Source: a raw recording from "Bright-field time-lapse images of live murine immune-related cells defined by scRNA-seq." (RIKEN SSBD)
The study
Single live mouse cells were filmed without labels on a Nikon Ti2-E inverted microscope (20x objective), then isolated by an automated cell picker and profiled by single-cell RNA sequencing, which assigned each cell's type. One set covers three cell lines (T cell, leukemia, hematopoietic progenitor); the other covers primary peripheral blood mononuclear cells (CD4+ T, CD8+ T and B cells).

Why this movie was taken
It is one of many recordings in a collection pairing live-cell images with sequencing-defined identity, and was not selected for a particular event. It is centred on one primary blood B cell; any other cell in view is of unknown type. Greyscale bright field, one focal plane, no reporter: brightness is optical contrast and depends on focus. 30 frames, 1 min apart, 0 to 29 min. The field is 32 x 32 µm, enlarged 4x (bicubic) from 100 x 100 to 400 x 400 px (0.08 µm per pixel as shown), with fixed contrast and no frames dropped or averaged. The crop appears re-centred on the cell in each frame (inferred), so travel cannot be read and neighbours or debris may shift. No treatment, stimulus or control is recorded; medium, temperature and substrate are unknown.

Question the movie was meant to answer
What do the outline, size, surface and internal texture of this B cell look like over 29 min, and do they change or stay the same?

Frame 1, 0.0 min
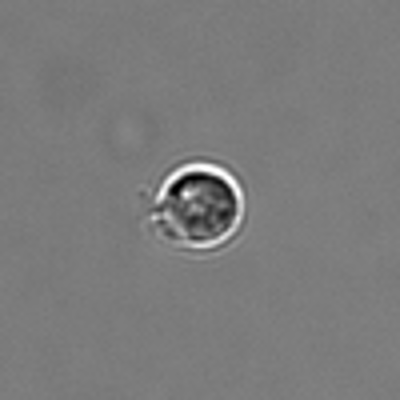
This is a single primary mouse blood B cell, its identity assigned later by sequencing. A resting B cell is known from other work to be a small lymphocyte packed mostly with nucleus: condensed chromatin, a thin rim of cytoplasm with few organelles, and a plasma membrane held by cortical actin and, in many lymphocytes, short microvilli. It waits for antigen through its B-cell receptor, and it can round up, or polarise into a leading edge and trailing uropod, by remodelling actin and myosin. With no recorded stimulus, the movie asks how stable that outline, surface and interior are over half an hour.

At the start the cell is compact, about 6 to 7 µm across including part of its refractive rim, as expected for a small, unenlarged lymphocyte. Most of its edge is smooth and round, so cortical tension probably dominates there. One flank differs: the cell carries a low, irregular protrusion with small knobs, set off from the round body by a straight pale boundary. This could be a ruffle, a bleb cluster, a uropod or attached debris; only its later behaviour can tell. The mottled interior probably reflects chromatin clumps overlaid by organelles, and one bright spot near the edge may be a vesicle or granule, though focus also shapes this contrast.

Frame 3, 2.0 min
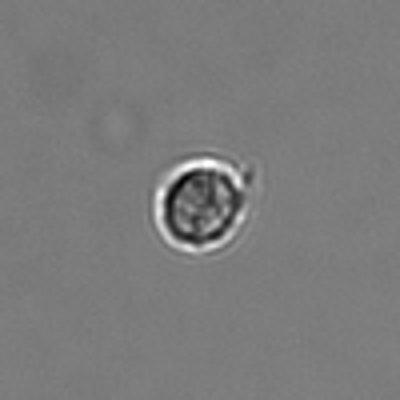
The B cell's surface is not fixed: within one minute it no longer shows the knobby protrusion and has an almost unbroken, round outline, and by 2 min it carries a much smaller knob on nearly the opposite flank, where the edge is slightly flattened. The cell could have withdrawn the first protrusion through actomyosin contraction and pushed out a second; blebs and ruffles in other cells turn over in about a minute. Equally, a loosely attached cell could have rolled, hiding one persistent protrusion or attached particle and bringing it back into view elsewhere. Frames a minute apart cannot separate these.

The interior is also rearranged: the bright spot near the edge is no longer recognisable, and a dark band now runs inward from the margin, possibly a nuclear fold or boundary between chromatin masses. Rolling would explain both changes, but a focus shift may contribute, so I would not infer chromatin remodelling. The body stays compact, with no clear polarisation into front and uropod.

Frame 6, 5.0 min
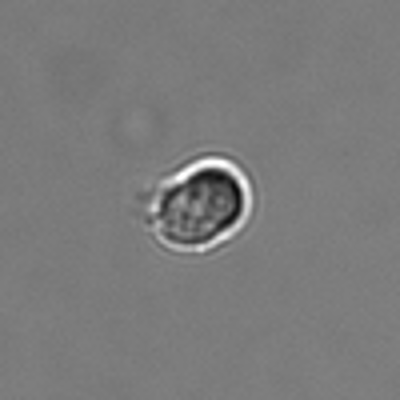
Between 4 and 5 min the B cell gives up its round shape and elongates, becoming roughly 1.3 times as long as wide with a shallow waist on both flanks. One end is smooth and rounded, while the other carries small knobs and faint projections. Until then it stayed nearly round: no knob was visible at 3 min, and two sat on separate flanks at 4 min. That pair weakens my earlier idea of a single protrusion rolling in and out of view.

The cell has probably begun to polarise, with actomyosin tightening the waist and pushing cytoplasm or nucleus toward the ends. In migrating lymphocytes a projection-bearing rear is typical of a uropod, but here the body has shifted about 1.8 µm toward the knobby end, judged against two faint background marks that keep a constant spacing. The knobs therefore lie on the side that led in this minute, which fits blebs or ruffles at a front, or a tether shortening and pulling the body, better than a trailing uropod. Passive drift, or an already elongated cell tipping from end-on to side-on, remains possible.

The interior now looks finer and more granular toward the knobby end, perhaps organelles beside the nucleus, though focus and viewing angle could contribute.

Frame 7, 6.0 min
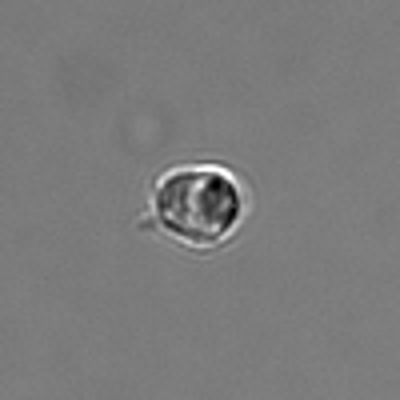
The B cell loses its waist within a minute but does not round up: it stays about 1.2 to 1.3 times as long as wide, with a blunt, slightly angular outline and its long axis turned by about 20 degrees. This probably reflects relaxation of the constriction while some elongation persists, so the waist was the brief feature. Length and width both look slightly smaller beneath a thinner, less even rim, so tilt or focus probably changed too.

The knobby end keeps its place: its several knobs and faint projections give way to one short, thin projection on the same side, and the body has moved a further 0.9 µm or so that way. That continuity favours a persistent surface specialisation. Because it lies ahead of the movement, it is more like a small bleb, filopodium or pulling tether than a uropod or a retraction fibre left behind, though stuck debris is still possible.

Inside, a pale band now separates two darker regions, one with a very dark patch near the smooth end. It may mark a nuclear indentation or the nucleus–cytoplasm boundary, but the changed view makes either uncertain.

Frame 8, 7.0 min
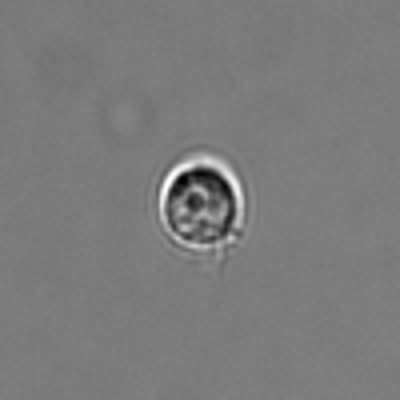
The B cell rounds up, losing the blunt corners of 6 min and settling into a smooth, slightly egg-shaped outline about 1.2 times as long as wide. It also shifts about 2 µm back, nearly reversing its movement between 4 and 6 min. Fairly even cortical tension would produce the outline, and the reversal shows that no front-to-rear polarity has held.

Its surface projections now sit roughly a quarter turn or slightly more around the margin, as a small knob beside a fine thread. The very dark internal patch has shifted the same way and still lies nearly opposite them. This shared shift favours the whole cell turning or rolling, perhaps on a loose attachment, over withdrawal of one projection and growth of another. A surface specialisation carried with the cell or stuck debris both remain possible.

The pale band has given way to a round dark spot partly ringed by a pale arc near the centre. It could be a chromatin clump, nucleolus or overlying organelle, but tilt or focus could produce the same change.

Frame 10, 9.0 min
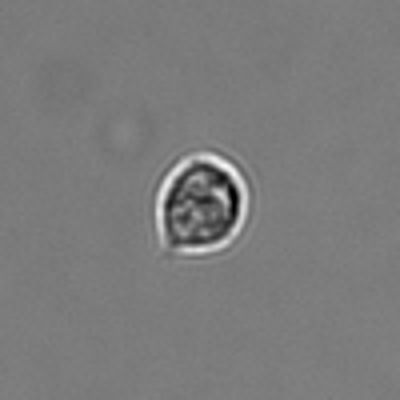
The B cell is actively reshaping rather than only turning. By 8 min it has lost its egg shape and drawn out along one axis, with a knob-tipped projection at one end and a blunt opposite end where the refractive rim breaks into a faint haze. By 9 min it is a teardrop with one sharp corner roughly across the cell from where the knob had been, and the rest of its edge is smooth. Rolling alone would not easily turn the nearly round outline of 7 min into these shapes. Local actin-driven protrusion and actomyosin contraction are more likely.

The hazy end could be a thin, spread front and the knob a uropod-like rear, but this arrangement lasted under two minutes. The 9 min corner may be a new tail, a small adhesion under tension or the old projection displaced.

The very dark patch lies beside the projection at 8 min, so its opposite position at 7 min was weaker evidence for turning than I suggested. By 9 min a dark crescent lines the flank away from the corner, with a pale arc inside it, possibly a nuclear edge or indentation, though tilt or focus contributes.

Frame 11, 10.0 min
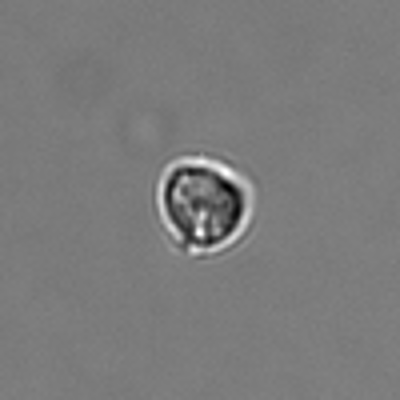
The B cell draws in its sharp corner but probably keeps the specialised surface site beneath it. The teardrop shortens into a rounder, slightly lopsided body, and almost where the corner was, a narrow dark gap now crosses the bright rim. A thin stalk or tether rooted there would look like this, so the corner was probably the base of a small tail or adhesion that has lost tension, though a stuck particle remains possible.

Across the cell and somewhat to one side, the membrane now bulges beside a flattened flank, and its rim is broader and dimmer. This could be a weak new protrusion, resembling the hazy end at 8 min, but one frame cannot establish a front.

The dark crescent stays on the same flank, arguing against a large in-plane turn. The pale arc inside it has gone, and two bright streaks now point toward the gap. They may be vesicles or cytoplasm beside a nuclear indentation, but tilt or focus could also produce them.

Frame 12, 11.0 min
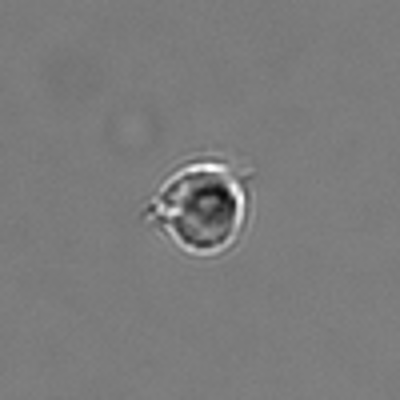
The B cell builds a tapered end again, this time with internal structure that looks organised around it. One side narrows to a short point tipped by a few small knobs, and bright bodies lie just inside, in line with it. The darker region, probably part of the nucleus, sits toward the opposite side. In migrating lymphocytes the uropod lies behind the nucleus and gathers organelles such as Golgi and mitochondria, so this may be a small uropod forming by actomyosin contraction.

The tip lies about a sixth of a turn from the rim gap of 10 min, and the bright bodies have shifted with it, as if the same site had moved. The dark region has not followed, so simple in-plane turning is unlikely, though tilt could contribute.

Near the earlier bulge, the cell instead bears a fine spike where its rim is interrupted. That could be a microvillus bundle, filopodium or retraction fibre, and it weakens my suggestion of a broad front there.

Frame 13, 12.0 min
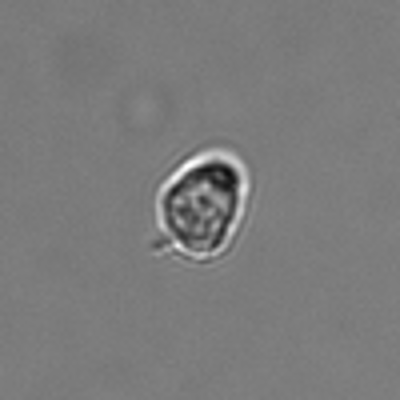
The B cell takes the small tapered end apart and stretches instead along a different axis, becoming about 1.3 times as long as wide, as at 5 min. The knob-tipped point has smoothed into a rounded shoulder, and a short, thin projection now leaves the flank beside the narrower end. The fine spike across the cell is no longer visible, so it was short-lived or has moved out of focus. Cortical actomyosin is probably redistributing tension faster than a stable front and rear can form.

The projection lies about a tenth of a turn from the old tip, and the darkest region has shifted the same way, so some turning probably accompanies the reshaping. The bright bodies no longer gather behind the projection, which weakens my uropod suggestion. Mottled texture now fills most of the interior, with a dark cap at the broad end, so equating the dark region with the nucleus is less secure. The broader, softer rim suggests tilt or focus contributes.

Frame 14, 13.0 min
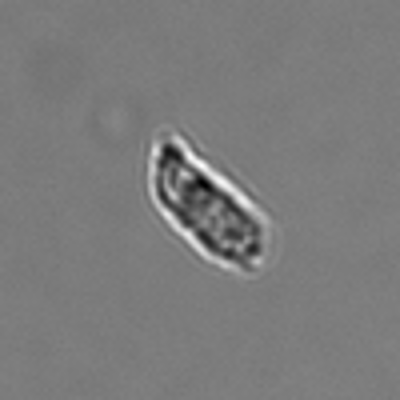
The B cell makes its largest shape change so far. Within a minute it stretches from about 9 to about 13 µm along its rim, narrows only slightly, from about 6.4 to 5.7 µm, and becomes over twice as long as wide. Its long axis also lies roughly 65 degrees from the one at 12 min, and its centre has shifted about 2.8 µm against the faint background marks. The outline covers about a quarter more area, so part of the change could be tipping or flattening, but a round cross-section of these dimensions would hold a volume close to that at 12 min, so real reshaping is plausible. Cortical actomyosin is probably squeezing the flanks while the ends extend or pull on adhesions, and a body this slim has probably forced its large nucleus to elongate too.

One end tapers to a blunt point with a dark cap, while the other is cut off obliquely, with a fainter rim and a sharp corner. Both ends reach beyond the former outline, the oblique one much further, so it is the better candidate for a thin front. The rim also weakens at the tapered tip, so that remains tentative. A pale arc behind the tapered end may mark a nuclear edge, with granular texture toward the other end. The thin flank projection is no longer visible, whether withdrawn, absorbed into an end or hidden.

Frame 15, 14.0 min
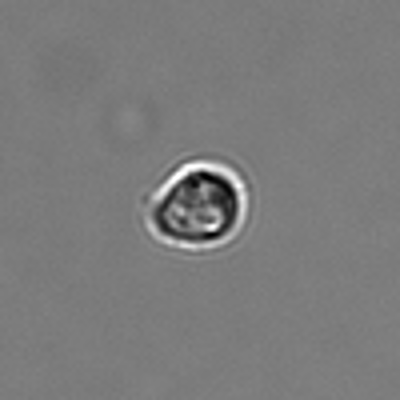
The B cell undoes its largest stretch within a minute, shortening from about 13 to 8 µm and widening slightly, from about 5.7 to 6.4 µm along the rim. Its centre also slides back about 1.8 µm, close to opposite the previous minute's shift, as the far-reaching oblique end is withdrawn. Shortening, widening and sliding back together suggest real recoil, as if the flanks relaxed or an end released from the substrate and cortical tension rounded the body again. Tipping toward end-on could add to the shortening. Such quick reversal shows the elongation was not held as a stable migrating shape.

Neither end survives as it was: the oblique end is gone, and the smooth body keeps one blunt corner, about a sixth of a turn from the old tapered tip. The rim is interrupted there, with a faint speck just outside, so this may be the remnant of a tail or adhesion, though a new site or stuck debris is possible.

Inside, a dark crescent lines the flank away from the corner, while rounded pale patches, one very bright, gather to one side. Probably the nucleus has rounded and organelles resettled beside it, but the view also changed.

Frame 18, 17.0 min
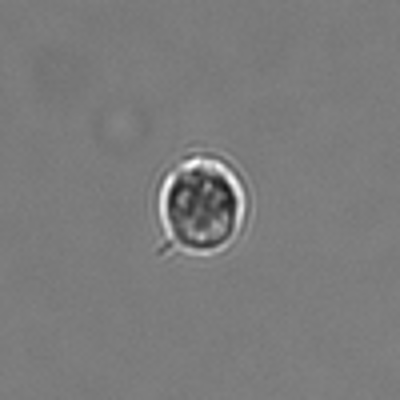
The B cell keeps its body fairly compact after the recoil while its surface stays active. By 15 min the blunt corner has softened and fine specks dot a neighbouring flank. At 16 min a patch of small knobs replaces about a quarter of the smooth rim on the far side, with a forked projection at its edge. By 17 min that flank is smooth again, and a straight, thin projection about 1.5 µm long leaves the opposite side of an oval body.

The knobby patch resembles the one at 0 min and is probably a ruffle, bleb cluster or small uropod seen obliquely. Actin-driven turnover could form and remove it this fast, but rolling could bring a persistent patch in and out of view. The thin projection grows near a bright rim spot seen at 16 min, so it may be a filopodium or retraction fibre, though attached debris is possible.

The interior changes from a dark half beside a pale half to an even mottle, probably chromatin clumps viewed from another angle or focus.

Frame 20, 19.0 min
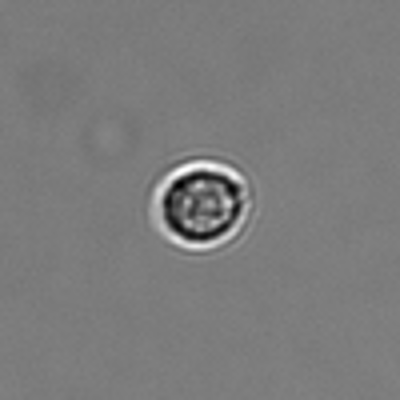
The B cell throws out and takes back another surface structure, again without settling into a migrating shape. At 18 min one end is flattened and slightly hollowed between two corners, one with a tiny spike and the other with a dark, blurred flap reaching sideways. Local actin-driven ruffling beside a contracted cortex could produce this, as could a small uropod seen obliquely. The flap lies nearly opposite the thin projection of 17 min, which is gone, so it is probably a separate structure unless the cell rolled.

By 19 min the body has rounded into a smooth oval, its long axis turned well away from that of 17 min. A narrow rim gap with a bright internal spot lies about a twelfth of a turn from the former flap, probably its remnant or base. Across the cell, the rim broadens into haze. This gap-and-haze pairing resembles 8 and 10 min, hinting at weak, recurring polarity, though tilt could mimic it. The thicker dark inner ring suggests a focus or height change, so the paler, mottled centre need not mean nuclear reorganisation.

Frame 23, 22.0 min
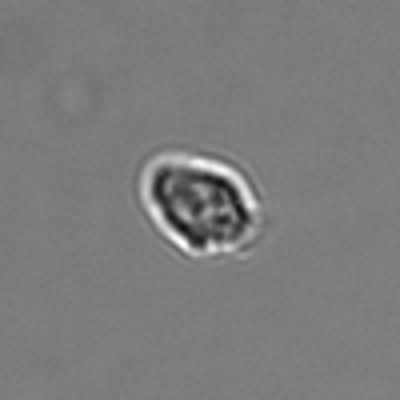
The B cell goes from almost round to elongated and, in the last minute, makes its largest shift so far, about 3.6 µm. At 20 min the body is a near-circle with an even rim. The haze of 19 min is gone, so that polarity was not held, but a faint veil trails from near the old rim gap. By 21 min two projections about a third of a turn apart, a thin spike and a knob, bracket a straightened flank. Tension between two adhesions or tails could pull the cortex straight like this.

By 22 min the spike is no longer visible and the cell is about 1.3 to 1.4 times as long as wide. The knob's site has become a blunt, ragged end with a broken rim and dark bodies just inside, opposite a smooth end with a broader, dimmer rim. Measured against the faint background marks, the body has moved toward the knob's site, so the ragged end led and the hazy end trailed in this minute. A ragged leading end fits blebs, ruffles or a tether pulling the body forward better than a uropod. Until now the cell had stayed within a few micrometres of one place, so it has probably released or shifted a loose hold, though passive displacement is possible. The ragged-and-hazy pairing recalls 8, 10 and 19 min, but tilt may contribute.

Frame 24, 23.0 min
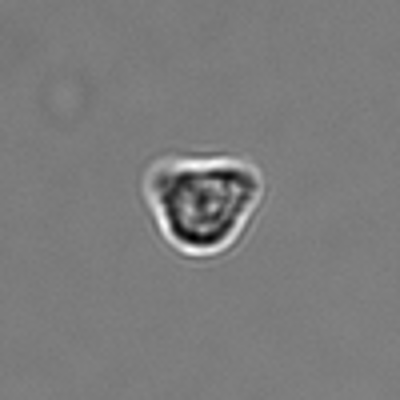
The B cell dismantles its ragged end and within a minute becomes a rounded triangle, while staying within about 1 µm of the place it jumped to. Two blunt lobes flank a slightly hollowed edge, opposite a smooth, rounded side. Actin-driven protrusion probably pushes out both lobes while tension pulls the cortex between them straight, as at 18 and 21 min. One lobe lies where the smooth, dim-rimmed end was and still has a broad, faint rim, so that site may have carried over as a thin protrusion. The other is about a seventh of a turn from the ragged end and could be its displaced remnant or a new front. Two competing protrusions would explain why no single axis lasts, although tilt could hide the ragged end.

Inside, a rounded, mottled region with a dark centre is bordered on one side by a pale arc and does not fill the lobes. It is probably the nucleus, leaving mainly cytoplasm and perhaps organelles, such as the bright body in one lobe, to occupy the corners.

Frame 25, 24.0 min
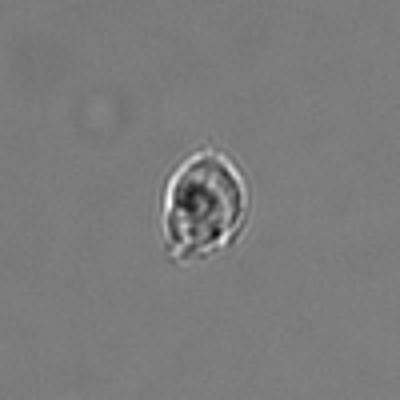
The B cell withdraws both lobes and slides back about 3 µm within a minute, undoing much of its recent jump, while a ragged pole reappears on an oval body about 1.3 to 1.4 times as long as wide. Withdrawal and return together suggest recoil toward a persistent hold, or failure of the new attachment, rather than sustained crawling. The ragged pole, with a broken rim, small knobs and a short oblique flap, occupies the side that was smooth and rounded at 23 min. The opposite end now tapers where the hollowed edge lay, with a tiny rim gap and speck at its tip. The two lobes therefore did not resolve into one winning front, as my competing-protrusion idea might predict; actomyosin has probably shifted contraction to a new axis, though rolling could have carried the 22 min ragged end here.

A very dark body and bright patches sit just inside the ragged pole, probably organelles, as in a uropod, but the slide back ran mostly across this axis and so does not mark the pole as front or rear. A dark curved region and a long pale arc beside it may mark chromatin and the nuclear edge. The much thinner rim indicates a focus or height change, which may also expose knobs hidden before.

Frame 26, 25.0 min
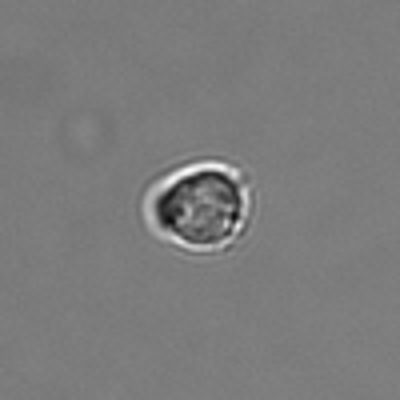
The B cell smooths over its ragged pole within a minute and becomes a broad egg shape about 1.2 times as long as wide, on an axis well away from that of 24 min. The knobs and flap are gone. The narrower end now has a broad, dim rim, while the other side carries a rim gap and, a little further round, a very dark body beside bright spots. This gap-and-haze pairing again resembles 8, 10, 19 and 22 min, so an uneven cortex probably keeps re-forming. The cell has shifted about 1.9 µm on a path pointing more away from the hazy end than toward it, as at 22 min, so the haze did not lead here either; it may be a trailing or slack, thin region.

A clockwise turn of about a sixth would carry the 24 min tip gap to the new gap and the ragged pole to the hazy end. The dark body, if it is the same one, moved the opposite way, so turning alone is an incomplete explanation. The mottled, rounded interior is probably mostly nucleus, but the thicker rim and dark inner ring indicate changed focus or height, which could also hide the knobs.

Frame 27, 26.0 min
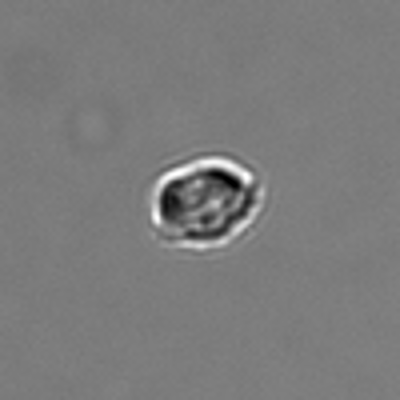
The B cell changes one whole flank while much of the rest keeps its place, becoming an angular oval about 1.3 times as long as wide. The rim gap of 25 min persists almost where it was, and a dark patch still lies inside the opposite end, so a large in-plane turn is unlikely this time. That end has lost its haze and regained a sharp rim, so the gap-and-haze polarity again lasted no more than a minute or so.

Between this gap and a second one near the other end, the cell has a dimmer outer edge with a dark band and a pale line running parallel inside it. This is probably a shallow ruffle or fold of cytoplasm pushed out by actin beside the main body, and it recalls the pale boundary at 0 min. The pale line could instead be the nuclear edge, and tilt could expose either. A dark crescent now lines the margin beside the older gap, perhaps chromatin or organelles, though focus contributes.

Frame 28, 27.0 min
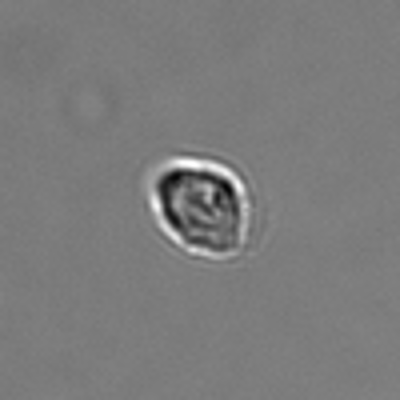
The B cell gathers the folded flank of 26 min into a single blunt corner and becomes a lopsided teardrop, about 1.3 times as long as wide, on an axis roughly 60 degrees from the last. Both rim gaps have closed, and the corner lies on the flank that had bordered them. Actomyosin has probably drawn that shallow fold into a tapered end. The dark crescent keeps nearly its old place, so in-plane turning alone does not explain the new axis, though tilt could contribute.

A faint thread or speck lies just outside the corner, perhaps a fine fibre or debris, while the broad opposite end has a dim, hazy rim. This resembles the uneven outline seen before, now without a clear gap. The body has also shifted about 1.8 µm, more toward the corner than the haze. If that movement is active, the tapered corner was pulled along or pulling, rather than a uropod trailing behind a hazy front.

The corner's even grey interior is probably mainly cytoplasm. Curved dark and pale bands cross the rest, perhaps nuclear folds or chromatin boundaries, but the thicker dark inner ring suggests focus or height changed too.

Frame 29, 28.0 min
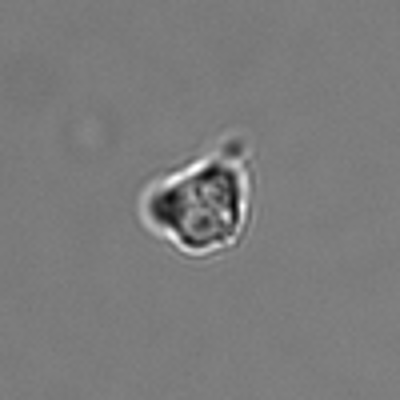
The B cell breaks its teardrop into several surface domains within a minute, becoming a rounded triangle, and shifts about 2.4 µm, opposite to the previous minute's movement. The reversal suggests the body is rocking about a loose hold rather than crawling. A blunt lobe extends close to where the hazy end was, about a twelfth of a turn away, and keeps its broad, dim rim above a shallow waist. This supports the haze as a thin or out-of-plane region that can fill with cytoplasm. The old corner holds its place on the cell as a small rim irregularity with a bright body just inside, so whole-cell turning is an unlikely explanation.

A blurred, dark round knob about 1.5 µm across now sits on a flank that was smooth at 27 min, with the rim dimmed beneath it. It is probably a bleb or ruffle, resembling the 18 min flap, though debris or a knob rolled into view is possible. It lies toward the side the body has moved to, as the ragged ends did at 5 and 22 min. The straight edge between knob and lobe again suggests cortical tension.

Inside, a pale ring surrounds a dark centre away from the lobe, as at 23 min, perhaps chromatin or a nucleolus, although focus contributes.

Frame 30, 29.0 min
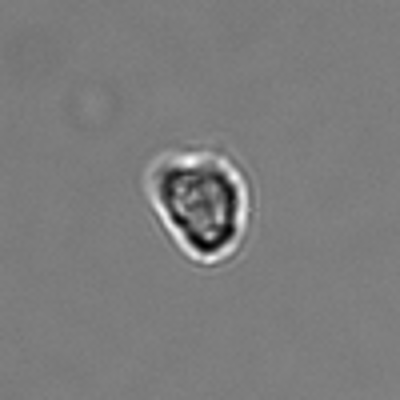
The B cell draws its separate surface domains back into one teardrop, about 1.3 times as long as wide, and rocks back about 2.3 µm, toward the tapered side. The knob has gone within a minute, leaving only a slight rim break near its site, which fits a retracted bleb or ruffle better than debris, though a particle could have detached. The blunt lobe and its waist are also lost. A broad, hazy end now spans much of the formerly straight edge, opposite a smooth tapered end with a bright body inside.

The haze and the corner with its bright body both shift about a tenth of a turn the same way, so some turning probably accompanies the reshaping. The pale ring is replaced by mottle, and the thicker dark inner ring again signals changed focus or height.

Over 29 min the cell stays a small lymphocyte but keeps no fixed outline; its outline covers about 14% more area in the last ten minutes than in the first ten, perhaps through flattening or focus rather than growth. Against the background marks it ends only about 3.5 µm from where it began, after some 38 µm of back-and-forth steps. Actomyosin probably keeps rebuilding short-lived asymmetries without holding one, so they produce little net travel. How its nucleus responds remains unresolved.

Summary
A small blood B cell is mostly nucleus, enclosed by thin cytoplasm and an actin-rich cortex. Actin can push out protrusions, while myosin contraction can round the cell or gather a rear tail (uropod). Known from other work, this machinery lets lymphocytes polarise and crawl.

Here the cell repeatedly became asymmetric without holding one axis. A compact body with one knobby flank (0 min) became nearly round, elongated with a waist at 5 min, stayed elongated at 6 min and was egg-shaped by 7 min. Teardrop and tapered forms followed (9 and 11 min). At 13 min it stretched to about 13 µm while narrowing only slightly, then recoiled within a minute. Knobs, a flap and thin projections came and went (16–18 min), and the cell was almost circular at 20 min. Between 21 and 22 min it jumped about 3.6 µm toward a knobbed, ragged end, and by 24 min it had slid much of the way back. A folded flank (26 min), a bleb-like knob (28 min) and a teardrop (29 min) followed, with further back-and-forth shifts. Actomyosin probably drove the reshaping, with turning, tilt and focus changes contributing.

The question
The movie answers partly. Outline and surface clearly change: compare 0, 9, 13, 14, 24 and 29 min. The cell alternates between round, teardrop, elongated and angular shapes, and smooth membrane alternates with knobs, spikes and blunt lobes, often within a minute. Of four B cells compared, this one is the most restless: it is more than 1.2 times as long as wide in about 43% of frames, against 0 to 17% in the other three. It usually measures about 8–10 µm including the rim. Its outline covers about 14% more area in the last ten minutes than in the first ten, but another B cell shows a similar rise as its rim thickens, so flattening or focus could explain it and volume cannot be measured from one plane. Internal texture also changes, with dark crescents, pale arcs and bright bodies appearing and disappearing. Focus and orientation change too (the thin rim at 24 min, the thick dark inner ring at 29 min), so these frames do not establish nuclear or chromatin reorganisation.

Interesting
1. A hazy, dim-rimmed end often faces a tapered tip or rim gap (8, 10, 19, 22, 25, 27 and 29 min). It is unlikely to be a leading edge: in all seven cases the cell had just shifted more away from the haze than toward it, while the ragged ends at 5 and 22 min lay on the side moved toward. Those ends may be blebs, ruffles or pulling tethers rather than uropods. Confidence is moderate for the pattern, low for mechanism, since several shifts were about 1 µm or less. Imaging F-actin and myosin in three dimensions every few seconds, with and without chemokine or myosin inhibition, would test it.

2. The stretch and recoil at 13–14 min may reflect release of an adhesion, with the nucleus deforming too. The cell centre moved out about 2.8 µm and back about 1.8 µm, which fits recoil. I am fairly confident of the shape change, unsure of the cause. A DNA dye plus contact imaging on adhesive and non-adhesive surfaces would separate adhesion from cortical squeezing.

3. Two faint background marks keep a constant spacing, so they give a reference for travel. Against them the cell moved about 38 µm in total but only 3.5 µm net. It stayed within a few micrometres of one place until 21 min, then its mean step doubled from about 1 to 2 µm per minute. This looks like a cell rocking on a loose hold. Human naive T cells given serum can similarly polarise for a few minutes on the spot without net displacement (PMC10562802). Confidence is moderate, because the marks could lie in the optics and passive displacement is not excluded. Uncropped tracking against beads fixed to the dish would settle this.

